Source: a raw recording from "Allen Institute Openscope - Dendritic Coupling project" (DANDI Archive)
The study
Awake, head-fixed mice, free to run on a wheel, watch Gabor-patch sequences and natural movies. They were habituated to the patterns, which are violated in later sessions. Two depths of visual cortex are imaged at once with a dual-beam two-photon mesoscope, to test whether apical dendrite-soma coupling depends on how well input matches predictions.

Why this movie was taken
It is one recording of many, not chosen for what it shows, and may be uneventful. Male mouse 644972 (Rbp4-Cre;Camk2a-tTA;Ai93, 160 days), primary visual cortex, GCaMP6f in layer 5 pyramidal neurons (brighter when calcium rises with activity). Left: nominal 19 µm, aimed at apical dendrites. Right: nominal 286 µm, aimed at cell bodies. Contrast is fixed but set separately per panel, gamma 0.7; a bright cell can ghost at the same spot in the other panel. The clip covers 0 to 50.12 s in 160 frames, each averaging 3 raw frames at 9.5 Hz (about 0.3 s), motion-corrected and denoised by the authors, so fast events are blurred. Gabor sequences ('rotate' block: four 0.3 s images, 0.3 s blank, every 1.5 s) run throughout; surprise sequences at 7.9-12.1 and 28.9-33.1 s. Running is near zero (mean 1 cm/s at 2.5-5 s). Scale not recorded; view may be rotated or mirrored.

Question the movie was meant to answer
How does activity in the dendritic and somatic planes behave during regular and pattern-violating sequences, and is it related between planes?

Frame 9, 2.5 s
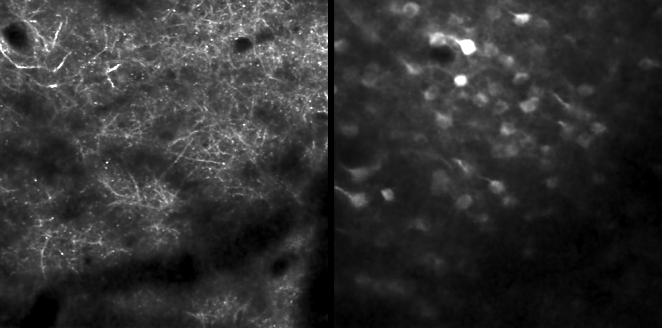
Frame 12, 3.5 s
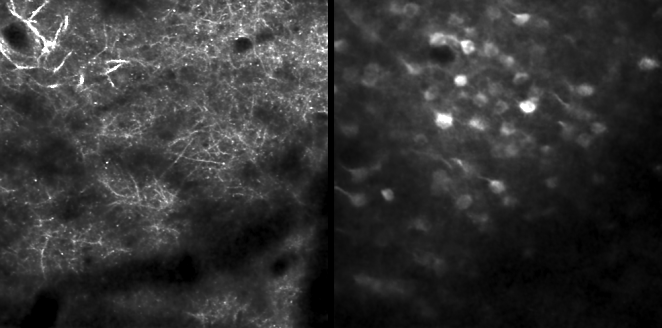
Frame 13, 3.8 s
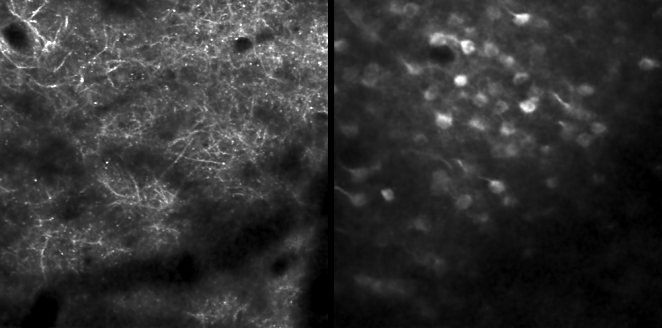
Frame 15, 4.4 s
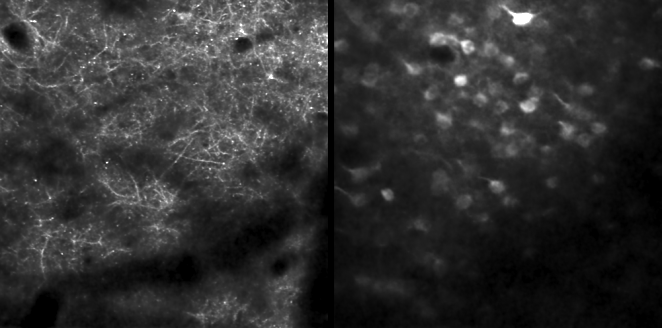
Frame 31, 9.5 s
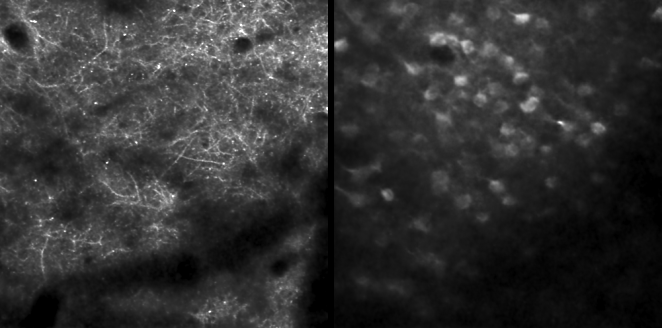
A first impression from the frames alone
Single layer 5 neurons fire on few sequences but at nearly the same phase of the Gabor sequence. Frames and notes give this vessel-side soma onsets near 2.2, 9.8, 29.0, 39.7 and 41.0 s. Extending the 1.5 s period from the given surprise-period starts (7.9 and 28.9 s, exactly 14 sequences apart) puts all five about 0.1-0.4 s after a sequence start. The small soma's onsets (23.3, 34.0, 35.3 s) fall at about 0.4-0.6 s. Inference: the cells may be unreliable from trial to trial yet selective for an early image, which would revise the notes' reading that the stimulus does not reliably drive single cells. The double burst at 39.7 and 41.0 s would then be two consecutive sequences, not intrinsic rhythm. Caveats: few events, 0.3 s bins, cells picked after the fact, and sequence phase extrapolated.

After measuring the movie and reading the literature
Rarely firing visual neurons keep sequence time
In one mouse, spots in deep visual cortex, mostly cell bodies, brightened on few repeats of a flashing pattern sequence, but about half of those that brightened three or more times did so at a consistent moment of the sequence.

What could not be tested comes first: the stimulus table and raw-rate traces are not available here, so which image or orientation a cell prefers is unknown. The claim was also not established in a second mouse.

The first reader proposed that single layer 5 neurons answer few Gabor sequences but at a fixed moment in them. Four of the five onsets listed for the vessel-side soma are there (frames 8, 32, 127 and a small rebound in 131). The fifth, at 29.0 s, belongs to a neighbour 23 pixels away. The small comparison soma fires at 0.11-0.40 s, not later than the first. Alone, both are borderline against the population's shared timing (p=0.045 and 0.068).

I then detected onsets at 79 deep-plane spots, mostly somata, without using stimulus times. Onset rate followed the 1.5 s sequence (p=0.0005). Of 24 spots with three or more onsets, 11 kept a tight phase (R>0.8), 6 beat shared timing individually, and 4 were loose. Together, timing within spots was far tighter than with labels shuffled (z=6.5); none of 34 sham periods came near, and it held with spots 30 px apart. The median active spot had an onset on 6% of sequences. The neighbour that owned the 29.0 s event is the clearest case: eight of eight onsets at 0.02-0.32 s.

The effect repeated clearly in one of four other Gabor movies, the same mouse next day (11 of 17 spots). In a second mouse onsets followed the sequence, but cell-specific phase was no better than the best sham periods. The first mouse's earlier violation-free session showed no secure effect, one movie had too few onsets, and a natural-movie control was negative.

Could the movie's making produce this? Frame averaging does not: random-frame trains pass at 5%, shared-onset trains at 3%. Denoising and 50 s excerpting limit the counts and blur phase by 0.3 s. Both panels' means also modulate at 1.5 s, even over vessels, so leaked light or diffuse neuropil may add to field means, but should not produce local, occasional transients at differing phases.

The likeliest cause, inferred only, is ordinary receptive-field preference for one image, with redrawn orientation perhaps explaining misses. Single spikes may also go unseen in layer 5 with GCaMP6f. Phase did not agree across days in 17 and 12 matched cells.

Element-preferring V1 cells in learned sequences are known in layer 2/3 (PMC10849505). What remains is a small layer 5 case in one mouse, and a correction: in this movie the stimulus drives some cells rarely, but on time.

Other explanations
1. Shared response after the blank, no cell-specific phase: enough for V and S (p=0.045, 0.068) and not excluded for 18 of 24 spots singly, but not for the field (z=6.5; simulated shared-onset trains pass only 3% of the time). About 10% as the whole story here; not excluded in rec_15985809. 2. Screen leak, crosstalk or motion at 1.5 s: both panels' means modulate at 1.5 s, even over vessels and a dark corner, so leak or diffuse neuropil may add to the field mean. It should not make ring-subtracted, local, occasional transients at differing phases. Under 3%. 3. Intrinsic ~1.3-1.5 s rhythm: the 39.7/41.0 s pair cannot exclude it; onsets over 3 s apart keep phase (cosine 0.48 against 0.13), which argues against it. About 3%. 4. Duplicate spots on one neuron, or frame averaging aliasing with the cycle: survives 30 px spacing with correlated spots merged (z=5.8); random-frame trains give 5% false positives. 5. Chance and post hoc choice: plausible for the two named cells alone.

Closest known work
Nearest: PMC10849505 (opened, passages): L2/3 mouse V1, ABCD sequences, cells classified by the element they prefer, peak times more stimulus-locked after training. Same: element-specific timing. Left as new: only that it appears in layer 5 single-trial onsets in one mouse, on few repeats. PMC10192216 (opened, passages): same stimulus family, somata and dendrites including layer 5; single-sequence traces of selected consistent ROIs; cites Homann et al. 2022 as stimulus origin (searched for, not found or opened). PMC10860604 (opened, passages): ROI-mean L2/3 and L5 responses. PMC7018721 (opened, passages): V1 cells answer natural images sparsely and variably while the population is reliable. PMC6974354 (opened, passages): L5 soma-tuft coupling; single spikes not detected with GCaMP6f in L5, so silence here may hide spikes.

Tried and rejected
29.0 s event in V: rejected, it is the neighbour's. S later than V: rejected. Shared timing alone: rejected for the field, not for V or S. Generalising to a second mouse: not supported; my earlier five-period check gave p=0.045 there, but a 1.9 s sham gave 0.039, threshold changes gave 0.004-0.09, and 2 of 34 sham periods matched it. Day 155: p=0.049 once, 0.18-0.31 at other thresholds. Surprise sequences as the driver: regular sequences alone give R=0.36; the higher onset rate in surprise periods (4.64/s against 2.78/s) was not pursued, having two periods and an early decline. Stable phase over days: not found. One sham period reached z 2.3 in rec_15984430 at 30 px spacing. A first per-cell script failed part-way and was rerun corrected; the last search was refused, quota used.

